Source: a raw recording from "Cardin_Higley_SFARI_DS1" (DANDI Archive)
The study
MeCP2 regulates gene expression; its loss causes Rett syndrome and its excess causes MECP2 duplication syndrome. The authors used widefield calcium imaging in awake, head-fixed mice to compare large-scale neocortical activity in control, CRISPR MeCP2 knock-down and MeCP2 overexpression animals.

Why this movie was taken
It is one of many recordings in that collection, from the overexpression group, and was not chosen for what it shows. The dorsal neocortex, both hemispheres, is seen from above; the view may be rotated or mirrored. GCaMP brightens with pooled neural activity, and each pixel pools many cells. Left: fluorescence, fixed contrast. Right: dF/F against each pixel's clip mean, black -2.1% to white +2.4%, smoothed. The authors corrected for blood flow, but changes along the midline and rear veins are likely residual blood signal; mottling is noise. The clip is 200 frames over 0 to 59.7 s, about 0.3 s apart, each averaging 3 raw frames (10 Hz); lines were subsampled and interpolated. No correction for motion or bleaching was added. Scale not recorded. No stimulus is listed. Wheel speed is near zero except at 0-2 s (mean 3 cm/s) and 38-40 s (2 cm/s); face movement is highest in these same bins (67 and 65 on a 0-100 scale).

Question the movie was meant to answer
Does cortical fluorescence change over this minute, where and when, and does any change coincide with running or face movement?

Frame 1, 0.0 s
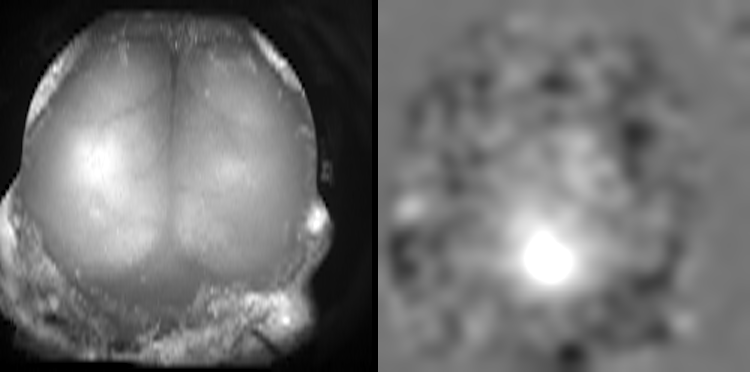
The dorsal neocortex of an awake mouse lies exposed to the camera, its two hemispheres meeting at the dark midline, where the superior sagittal sinus runs. Excitatory and inhibitory neurons here form motor, somatosensory, visual and retrosplenial areas linked by thalamic input, corticocortical axons and the callosum. When neurons fire, calcium enters and GCaMP brightens, so each pixel reports the pooled activity of many cell bodies, dendrites and axons. In other work, running and facial movement raise cortical activity broadly through cholinergic and noradrenergic arousal systems. This animal overexpresses MeCP2, which could alter synaptic gene expression and the excitation-inhibition balance, but one animal without a control cannot show that effect. The recording tests whether activity follows behaviour.

The mouse is running slowly and its face is moving strongly, yet most of the cortex sits near its clip mean, with only patchy, weak deviations. The exception is a saturated focus at the rear midline, with a halo reaching into neighbouring medial cortex. Its position, where the sagittal sinus meets the rear veins, makes residual blood-volume change the likelier source; retrosplenial activity could contribute to the halo. The stronger raw fluorescence of one hemisphere probably reflects uneven expression or illumination, since dF/F there is unremarkable.

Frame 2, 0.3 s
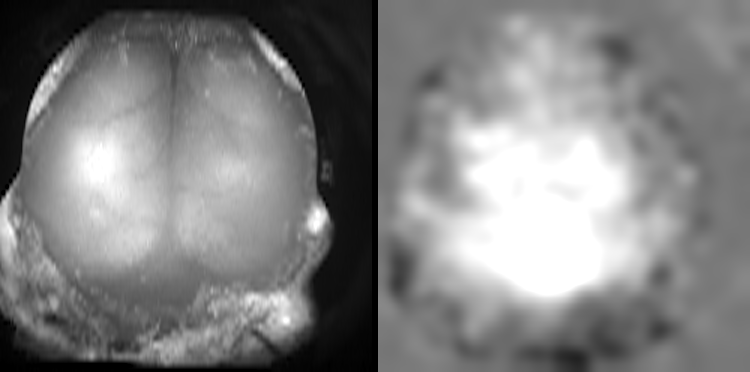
Neurons across medial and posterior cortex become active together in both hemispheres. Within one 0.3 s step, GCaMP dF/F in probable retrosplenial cortex climbs from an already raised +1.4% to about +3%, beyond the top of the display, while its flanks, probably medial parietal and visual areas and trunk or hindlimb somatosensory cortex, jump from about +0.5% to more than +2%. Medial frontal cortex brightens less, and the lateral margins stay near or below their mean, so the rise is broad but not global.

This speed suits calcium entry during a synchronous burst of firing better than a blood-volume change, which usually develops over a second or more. The roughly matched bilateral pattern suggests shared thalamic or arousal drive, with callosal axons helping to couple the sides. Limb feedback from running could add to it. The surface vessels show no measurable sideways shift, so brain movement in the image plane cannot supply a change this large, though movement in depth is not excluded. The 2 s behaviour bins show overlap, not which came first. The earlier halo now looks more like early retrosplenial activity, although its midline core may still be vascular.

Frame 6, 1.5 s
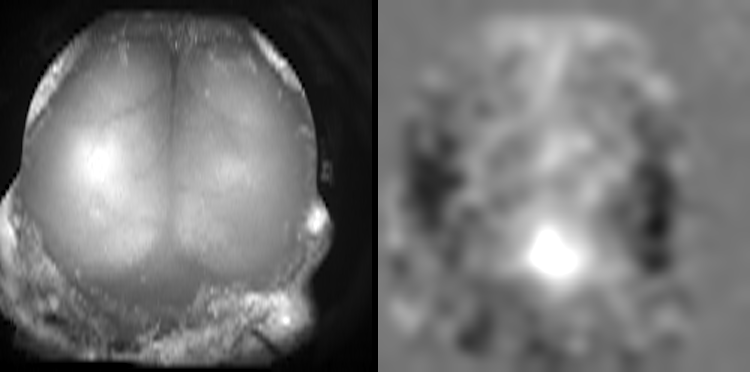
The cortical burst dies away within about 1.5 s, and areas leave it at different rates. The medial parietal and visual flanks go first, from above +2% to about +0.6% by 0.9 s. Retrosplenial cortex loses half of its peak by 0.9 s but stays about 1% above its mean at 1.5 s. A matched pair of patches farther forward, probably limb or trunk somatosensory cortex with adjoining motor cortex, instead holds near +2% until 1.2 s and then drops steeply, to about +0.5% at 1.5 s. Firing has probably fallen as pumps and buffers clear calcium; GCaMP's own slow decay means spiking likely stopped earlier than the signal. The forward plateau could reflect limb feedback, but the 2 s behaviour bin cannot show whether movement ended too.

The rear midline focus stays saturated and even widens slightly after 0.9 s, separating it from the surrounding burst and strengthening the vascular reading of its core. In other mice the large veins draining to the sagittal sinus lose haemoglobin soon after running starts (PMC11931294), which would brighten such a spot. Lateral cortex on both sides now drops below its mean, either through reduced firing or a delayed blood-volume rise that correction missed.

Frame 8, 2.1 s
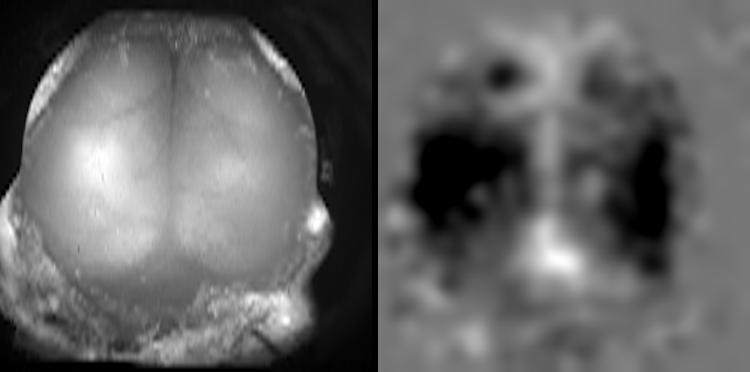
Lateral cortex in both hemispheres falls further below its clip mean, probably because somatosensory populations are firing less after the burst. At 1.8 s the deficit is a pair of narrow lateral strips. By 2.1 s it has widened, reaching about -3.6% in one hemisphere, beyond the bottom of the display, and there it has spread medially across much of probable whisker and limb cortex, while smaller dips appear in frontal cortex.

This spread within 0.3 s fits withdrawal of activity as calcium clears. Delayed blood inflow is still possible. The lateral strips brightened least in the burst, so a purely local after-effect explains them poorly, but the deficit now also covers the forward patch that was still strongly active about a second earlier, where a local after-effect is plausible. The timing is close to the end of the running bin, though its 2 s width cannot establish a link.

The rear midline focus shrinks sharply, then partly extends forward again. Such quick swings weaken my purely vascular reading of its core; retrosplenial activity may contribute.

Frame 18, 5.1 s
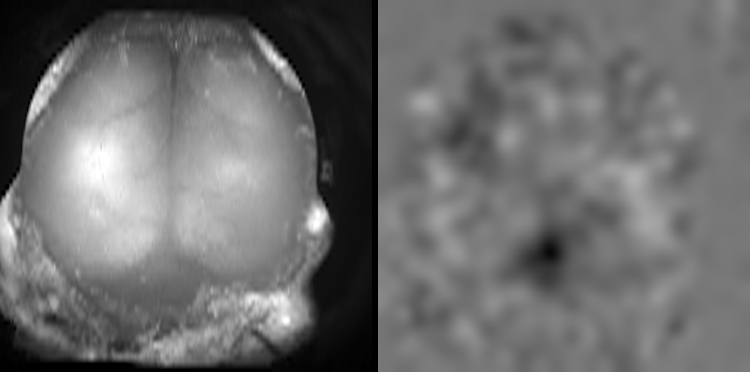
The cortex settles back toward its clip mean over about 2 s, with the two hemispheres recovering unequally. Lateral somatosensory cortex is still strongly depressed on both sides at 2.7 s. One hemisphere begins to lighten by 3.0 s, while the other keeps a deep deficit over probable limb and whisker cortex, still near -1.8% at 3.9 s, and recovers mainly between 3.9 and 4.8 s. That slower patch overlaps the brightest raw fluorescence, so stronger GCaMP expression or imperfect blood correction may exaggerate it. Somatosensory firing could be returning after the running bin, but recovery this gradual also suits blood volume relaxing after a delayed inflow.

A narrow bright strip follows the sagittal sinus and forks at the rear, then fades from back to front by 5.1 s. The rear focus fades by 4.2 s and inverts to a dark spot by 4.5 s. This vessel-like form restores the vascular reading of the midline core that I weakened at 2.1 s, although neighbouring retrosplenial neurons probably joined the early burst.

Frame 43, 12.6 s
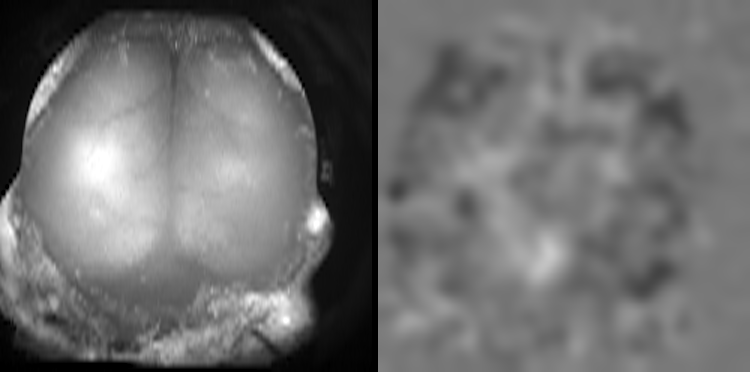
A second, briefer burst recruits medial cortex while the wheel stays still. At 6.0-6.3 s medial cortex is about 1% below its mean on both sides, around a saturated dark rear midline focus. By 6.9 s GCaMP dF/F reaches about +2% over probable retrosplenial cortex and +1.4% over medial parietal and visual areas, with probable limb cortex nearer +1% and frontolateral cortex close to its mean. Medial cortex has lost two thirds of this by 7.2 s. The map closely resembles the opening burst, so running is not required. Face movement is raised in this bin (40, against 17 and 16 on either side); in other resting mice, whisker twitches come with cholinergic and noradrenergic axon activity across dorsal cortex (PMC10238096), a plausible drive here.

A shallower aftermath follows: at 7.5-7.8 s a dark band crosses both hemispheres over probable somatosensory and motor cortex, about 1% below its mean or lower. Mild broad rises come at 9.0 s and 12.3 s, the second (about +1.2% medially) again in a bin with face movement of 40.

The rear focus is saturated bright at 6.9 s, dark at 10.2 s and saturated again at 12.3 s, so it does not need running. Its compact core still looks vascular, although the medial halo leaves room for retrosplenial activity.

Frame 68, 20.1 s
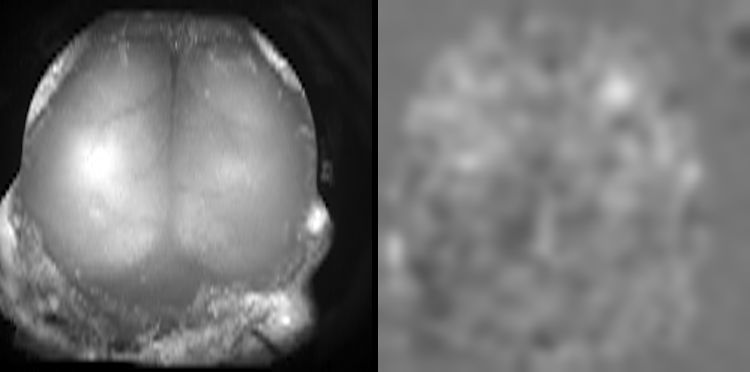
The resting cortex keeps moving between weak high and low states, with no running to explain them. The rise at 12.3 s gives way at 12.9-13.2 s to a dip of about 0.6% across both hemispheres. At 13.8 s medial cortex brightens by about 1% on both sides of the midline, probably retrosplenial and adjoining parietal areas, and is back near its mean by 15.0 s.

After patchy brightening at 17.7 s, the strongest rise of this stretch comes at 18.0 s, a broad, bilateral state lasting one 0.3 s step: about +1.5% in retrosplenial cortex and in probable limb cortex of one hemisphere, less in the other. Its map resembles the earlier bursts, yet face movement is not raised in the bins around it (27, then 19), so this network can probably co-activate without much movement. By 18.6-18.9 s most of both hemispheres sits about 0.5% below its mean, then by 20.1 s is at or slightly above it, mainly in frontal and lateral cortex. Tissue behind the cortex does not dim at 18.9 s, which argues against a lamp fluctuation. Reduced firing after the shared rise or a blood-volume swing could produce this dip.

The rear midline focus brightens at 13.8, 16.2, 17.7 and 18.0 s, sometimes alone, consistent with a partly vascular core. A small one-sided frontal spot at 20.1 s, over probable motor cortex, may be local firing or noise.

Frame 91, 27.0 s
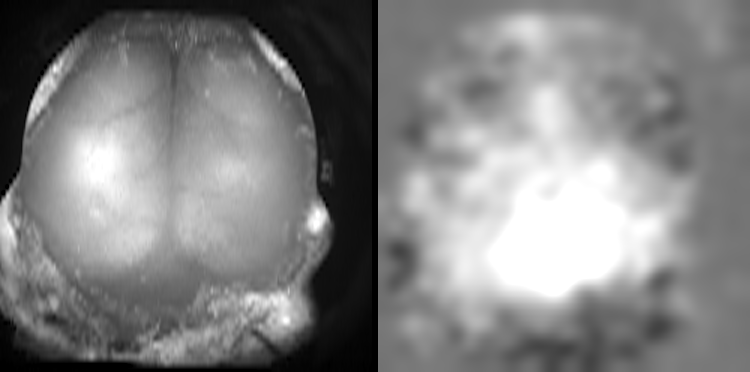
Retrosplenial and neighbouring medial parietal and visual areas become strongly active together again, with the wheel still but face movement raised. Until 25.8 s the cortex shows only weak, shifting states: a frontal rise at 20.4 s that turns into a dip at 21.0-21.3 s, a faint bilateral rise near 24 s, then near-mean signal with a small dark spot near the rear midline. At 26.7 s a broad bilateral rise appears in one step, with retrosplenial cortex going from about +0.3 to +1.9%, and by 27.0 s GCaMP dF/F there is near +3%, beyond the display, with visual areas above +2%. Probable limb and trunk somatosensory cortex reaches about +1.9%, less than in the opening burst, and frontolateral cortex stays near or below its mean.

This closely repeats the opening burst's map, so running is not required. Face movement in this bin averages 43, up from 18 in the bin before, so a facial or small body movement with its arousal drive is a likely companion, although the 2 s bin cannot order them. The 0.6 s rise suits synchronous firing. Surface vessels do not shift measurably, and tissue well behind the cortex dims rather than brightens, so neither in-plane brain movement nor the lamp explains it. Brightening just behind the hemispheres probably comes from rear veins or scattered light.

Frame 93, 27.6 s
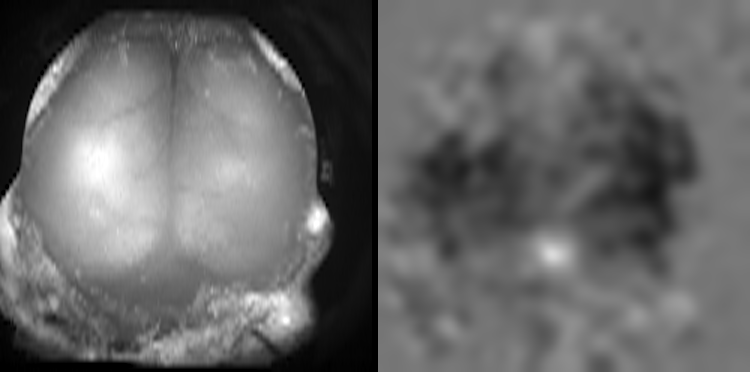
Medial posterior cortex drops out of its shared active state almost at once, and lateral cortex then falls below its mean on both sides. Retrosplenial cortex falls from about +3% to +1% by 27.3 s and below its mean at 27.6 s, leaving a saturated rear midline focus that shrinks and weakens by 27.6 s. Probable whisker and limb somatosensory cortex is now about 1% below its mean in both hemispheres, somewhat more widely in the one with weaker raw fluorescence, so strong GCaMP expression cannot alone explain these deficits.

The sequence repeats that of the opening burst, but faster and with the wheel still, so the lateral dip does not require running to stop. Reduced firing, perhaps through lost thalamic drive or local inhibition, could produce it. Losing two thirds of the signal in 0.3 s is possible only for a fast indicator after firing has stopped: in fly neurons recent GCaMPs halve in about 0.14-0.28 s (PMC10060165), and the variant here is not stated. Streaks in tissue behind the cortex vanish in the same step, a hint that the animal moved, but the surface vessels show no measurable sideways shift. In-plane brain movement therefore cannot account for the 27.0 s peak, while movement in depth or a fast blood change could still colour it.

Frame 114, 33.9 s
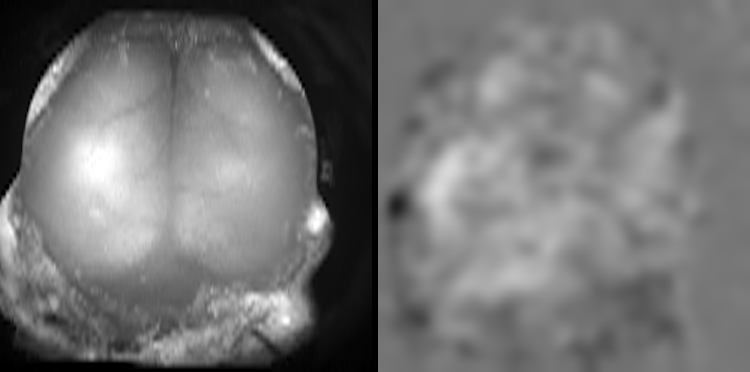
The cortex recovers from this burst through nearly the same sequence as after the first, with the wheel still. At 27.9 s the rear midline focus brightens to saturation again while lateral cortex stays depressed. Lateral somatosensory cortex remains depressed on both sides at 28.8 s, while a bright strip follows the sagittal sinus and forks along the rear veins. By 29.1 s the rear focus has inverted to dark, and by 29.7 s most cortex is near its mean. Probable whisker somatosensory cortex then rises to about +1.3% in both hemispheres at 30.6 s, medial cortex dims by nearly 1.5% at 31.5 s around a saturated dark rear focus, and a mild, broad bilateral rise follows by 33.9 s.

The vein-shaped signal and inversion over seconds suggest blood volume or oxygenation changing after the burst, with imperfect correction. The paired lateral rise could be renewed somatosensory firing or a vascular rebound. The medial trough comes 4.5 s after the burst's peak, close to the delay of the trough at 6.0-6.3 s after the opening burst, so both now look like late aftermath, probably vascular at least in part.

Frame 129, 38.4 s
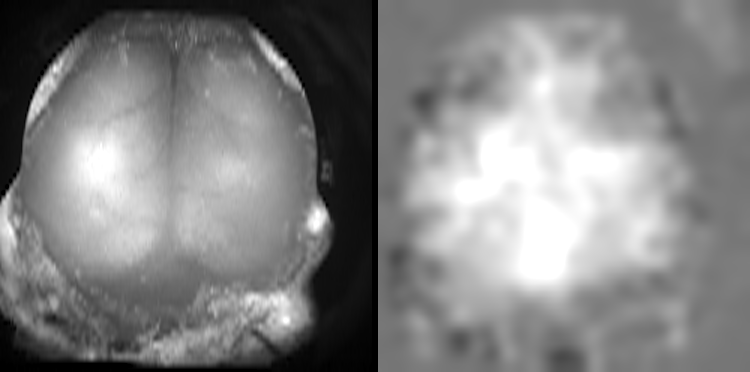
Somatosensory and motor areas now join retrosplenial cortex in another strong bilateral burst, in the second bin with running and high face movement. Beforehand the resting cortex stays fairly close to its mean: paired dips cross probable limb and whisker cortex at 34.8 s, a mild rise of nearly 1% covers most of both hemispheres at 36.3 s, and a compact dark spot occupies the rear midline from 36.6 to 37.2 s and is gone by 37.5 s. At 38.1 s medial, forward and even lateral cortex brighten together by 1 to 2%. By 38.4 s GCaMP dF/F saturates along medial posterior cortex and in a pair of patches farther forward, probably limb and trunk cortex with adjoining motor cortex. Frontal midline cortex also brightens, while frontolateral cortex stays near its mean.

The paired patches match those that held their level in the opening burst and were weaker at 6.9 and 27.0 s without running, whereas medial cortex is no stronger here than then. Limb feedback or motor commands therefore probably add to a shared arousal drive. The rise takes at most 0.6 s, which favours synchronous firing, and surface vessels do not shift measurably. The 2 s behaviour bins cannot show whether cortex or movement led.

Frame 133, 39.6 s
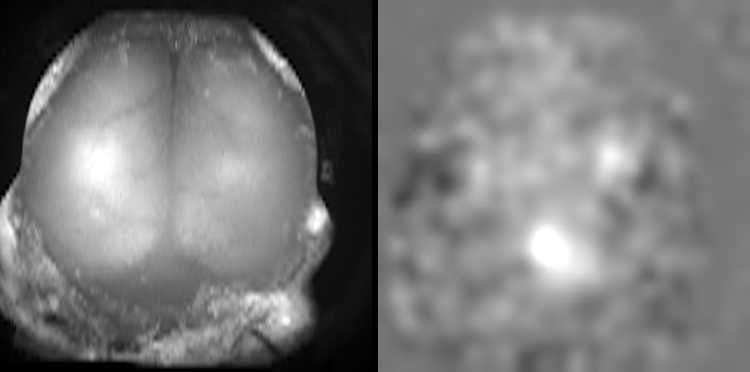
Retrosplenial and parietal areas lose much of this burst first, while probable limb and trunk somatosensory cortex with adjoining motor cortex holds its level for about another second. By 38.7 s medial posterior cortex has fallen from above +2% to below +1%, but it then stays about 1% above its mean through 39.6 s. The paired forward patches remain near +2% through 39.3 s, more strongly in the hemisphere with brighter raw fluorescence; by 39.6 s only a small spot stands out on the other side, and lateral cortex beside the fading patch has begun to dip. This repeats the opening burst's order; without running at 27.0 s the forward areas fell to about +0.5% in 0.3 s. Limb feedback or motor commands during running could therefore sustain them, although so few bursts cannot prove it.

The rear midline flips from saturated bright to dark at 38.7 s, then to a small bright focus at 39.0 s that has enlarged by 39.6 s. Such reversals are too fast for GCaMP decay alone or for ordinary blood-volume change. The vessels do not shift measurably in the image plane, so rapid changes in venous calibre or brain movement in depth are likelier causes, and I would trust the medial peak at 38.4 s less than the steadier forward patches.

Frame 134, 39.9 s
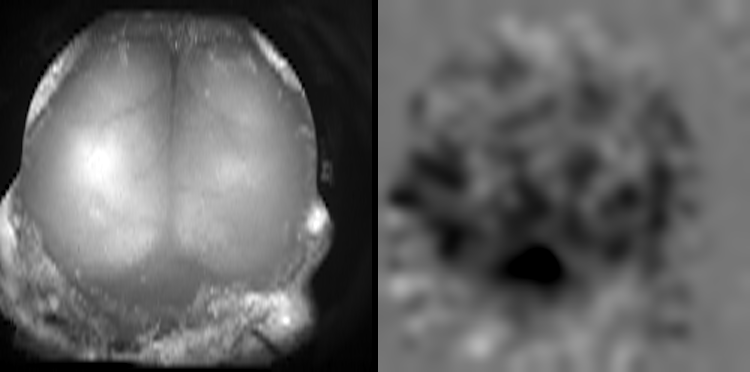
The whole active state collapses in a single 0.3 s step. Retrosplenial, parietal and visual cortex swing from +0.5 to +1% to between -1.2 and -1.5% on both sides, as far below their mean as lateral somatosensory cortex, and the forward patches fall from above +1% to about -0.5%. Frontal cortex drops too, but less. This is the largest one-step fall of signal over the cortex so far. Lateral deficits followed the earlier bursts, so reduced firing as thalamic or arousal drive falls is part of a reasonable reading, with delayed blood inflow an alternative. The animal is still within the running bin, whose width cannot show whether movement has already stopped.

The rear midline swings from above +2.4% to about -2% in the same step, and the dark focus sits slightly farther back and more to one side than the bright one did. Neither GCaMP decay nor ordinary blood-volume change readily explains so large and broad a reversal. Bone and tissue well behind the cortex do not change, which rules out the lamp, and surface vessels do not shift measurably in the image plane. A sudden pressure-driven change in cortical and venous blood, or movement in depth, may therefore exaggerate the drop in activity.

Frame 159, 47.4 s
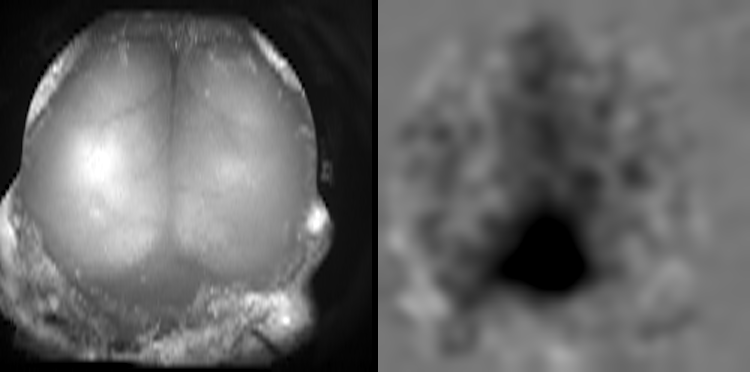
The cortex goes through the aftermath of this burst, recovering laterally within a few seconds while the midline falls well below its mean. Probable limb and whisker somatosensory cortex is most depressed at about 40.5 s, to roughly -3% in the hemisphere with brighter raw fluorescence. At 41.1 s that side is still deep below its mean and the other nearly recovered, while a bright strip follows the sagittal sinus and forks along the rear veins. By 42.3 s lateral cortex is near its mean and the strip has almost gone. This vein-shaped sequence has now followed the three largest bursts, with or without running, so it probably reflects blood volume or oxygenation.

Medial cortex then dims twice. From 42.6 to 43.5 s it falls by up to 1.6% around a saturated dark rear focus, with frontal cortex about 1% down. This trough comes nearly 5 s after the burst's peak, like those at 6.0 and 31.5 s, so it is probably a late vascular aftermath. After partial recovery at 43.8-44.4 s, the dark focus keeps a halo and by 47.4 s expands into a saturated wedge, with weaker dimming forward along the midline. The wheel is nearly still and face movement low (15). Blood pooling in the sinus and veins, imperfectly corrected, fits best; reduced retrosplenial firing could add.

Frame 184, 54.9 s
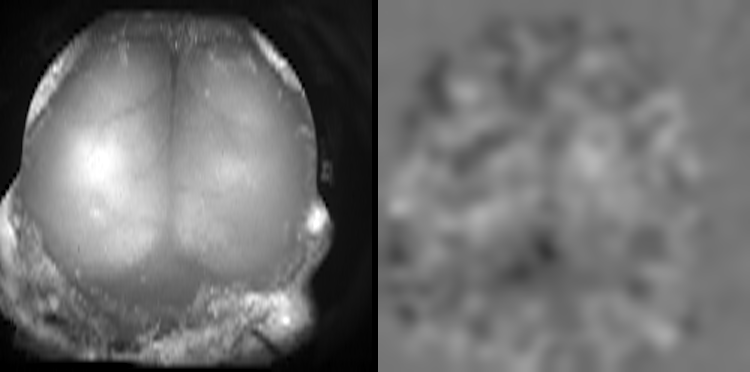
The cortex returns unevenly to a quiet resting state, with no burst visible, the wheel still and face movement low. The medial trough waxes and wanes rather than simply fading. It is still about 1.5% below the mean at 48.0 s, and by 48.3 s medial cortex is back near its mean. By 48.6 s the saturated wedge has shrunk to a small spot, but it deepens again at 48.9-49.5 s, almost vanishes at 49.8 s and returns at 50.1-50.7 s. Lateral cortex on both sides sits mostly slightly above its mean meanwhile. At 51.0 s the midline core turns dark again even though lateral and frontal cortex stay mildly bright, so it varies separately from the wider cortical signal. That independence and its compact shape favour residual signal from the sinus and rear veins. Swings this quick are fast for passive blood pooling, but the vessels show no measurable sideways shift and behaviour is quiet, so rapid venous changes remain likelier than in-plane brain movement.

The mild lateral rise could be low-level spontaneous firing or a vascular shift. At 53.7 s a faint, rounded dimming spreads from the midline, further into one hemisphere, over probable retrosplenial and parietal cortex; it may be reduced firing. By 54.9 s it has largely gone, leaving weak frontal dips and a small midline spot barely above the mottling.

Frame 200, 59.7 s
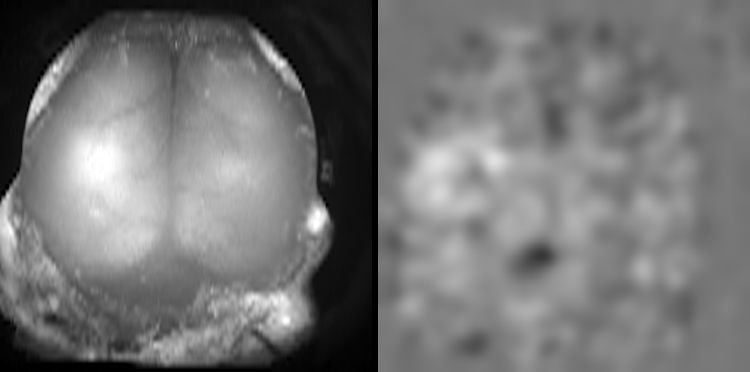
The minute ends with the cortex at rest, its areas drifting through weak states without another burst. Medial and frontal cortex dims mildly at 55.8 s, then lateral cortex, probably whisker and limb somatosensory areas, brightens on both sides at 56.4 s and is patchy again by 57.3 s. This pairing suggests a brief shared thalamic or arousal input, though a vascular shift is possible. By 59.7 s a patch over similar cortex brightens mainly in the hemisphere with stronger raw fluorescence, so it may be local firing or simply better-detected signal; medial cortex rises by nearly 1% with it.

The rear midline core darkens at 55.8, 57.3 and 59.7 s but nearly vanishes between, and at 57.3 s a faint dark line runs forward along the sagittal sinus, consistent with residual blood signal.

Over the minute, medial cortex burst strongly four times, at 0.3, 6.9, 27.0 and 38.4 s. Two of these fell in the running bins and two, with the wheel still, in bins where face movement was also raised (40 and 43). Face movement, with whatever arousal or body movement accompanies it, therefore matches the bursts better than running does, although the smaller rise at 18.0 s came without it. Running perhaps prolongs the forward patches. Without controls, none of this can be assigned to MeCP2.

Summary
Excitatory and inhibitory neurons of the dorsal cortex share thalamic, callosal and arousal input, and GCaMP reports their pooled calcium. In this mouse the cortex mostly drifted through weak states near its mean, broken by four roughly bilateral bursts (0.3, 6.9, 27.0 and 38.4 s), the second smaller and briefer, plus lesser rises such as 12.3 and 18.0 s. Each burst centred on probable retrosplenial and medial parietal or visual cortex, peaking there at about +2 to +3%, and largely spared frontolateral cortex. In the two that overlapped running, paired patches of probable limb and trunk somatosensory cortex with adjoining motor cortex held near +2% for about a second while medial cortex lost half its signal; in the other two they were weaker and faded within 0.3-0.6 s. Lateral somatosensory cortex then fell below its mean on both sides (1.5-3 s, 7.5-7.8 s, 27.6-28.8 s, 39.9-41.1 s) and recovered over one to several seconds. After the two later large bursts a medial trough followed at about 4.5-5 s (31.5 and 43.2 s), and a similar one came at 6.0 s after the first. The rear midline repeatedly reversed sign and became a saturated dark wedge at 47.4 s. Its compact core and vein-shaped forks suggest residual blood signal; surface vessels showed no measurable sideways shift, so in-plane brain movement explains little of it.

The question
The movie answers partly. Cortical dF/F clearly changes: medial posterior cortex brightens on both sides at 0.3, 6.9, 27.0 and 38.4 s, with forward patches strongest in the first and last, and lateral cortex dims after each. Two bursts fall in the two bins with running and the highest face movement (0-2 and 38-40 s; 67 and 65). The other two occur with the wheel still, but in bins where face movement also rises (6-8 s, 40; 26-28 s, 43, the third highest). Strong medial activity therefore coincides with face movement more consistently than with running, which is not required. The match is not complete: the smaller rise at 18.0 s came without raised face movement, and the bin after the last burst kept face movement at 42 while the cortex was depressed. The 2 s bins cannot show which leads. Blood signal leaves amplitudes uncertain, especially at the rear midline, and movement in depth is untested. One animal without controls shows nothing about MeCP2.

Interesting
1. Medial posterior cortex repeated nearly the same map at 6.9 and 27.0 s without running, both times with raised face movement. In other resting mice, whisker twitches and whisking come with cholinergic and noradrenergic axon activity across dorsal cortex (PMC10238096), and whisking bouts come with subtle whole-body twitches (PMC13326863), so a twitch with its arousal drive could recruit this network. Confidence is moderate. Pupil, whisker and body video at full frame rate, with axon imaging, would test it.

2. Probable limb and trunk cortex held its level only in the bursts that overlapped running. Limb feedback or motor commands could sustain it. Confidence is low with two such bursts. Aligning many wheel onsets and offsets, comparing passive limb movement, and silencing motor cortex would separate these.

3. Lateral somatosensory cortex fell below its mean after every burst, even where it had barely brightened, and the rear veins brightened and then darkened around the largest ones. The dip could reflect withdrawn thalamic drive, inhibition or uncorrected blood inflow. In other mice, running first lowers haemoglobin in the large draining veins and then raises it in barrel-cortex vessels (PMC11931294), and blood alone can mimic activity at running onset in GFP-labelled cortex (PMC12119086), so part may be vascular. The sequence is fairly certain, its cause is not. Reflectance imaging, a calcium-insensitive fluorophore and electrodes in lateral cortex would distinguish them.

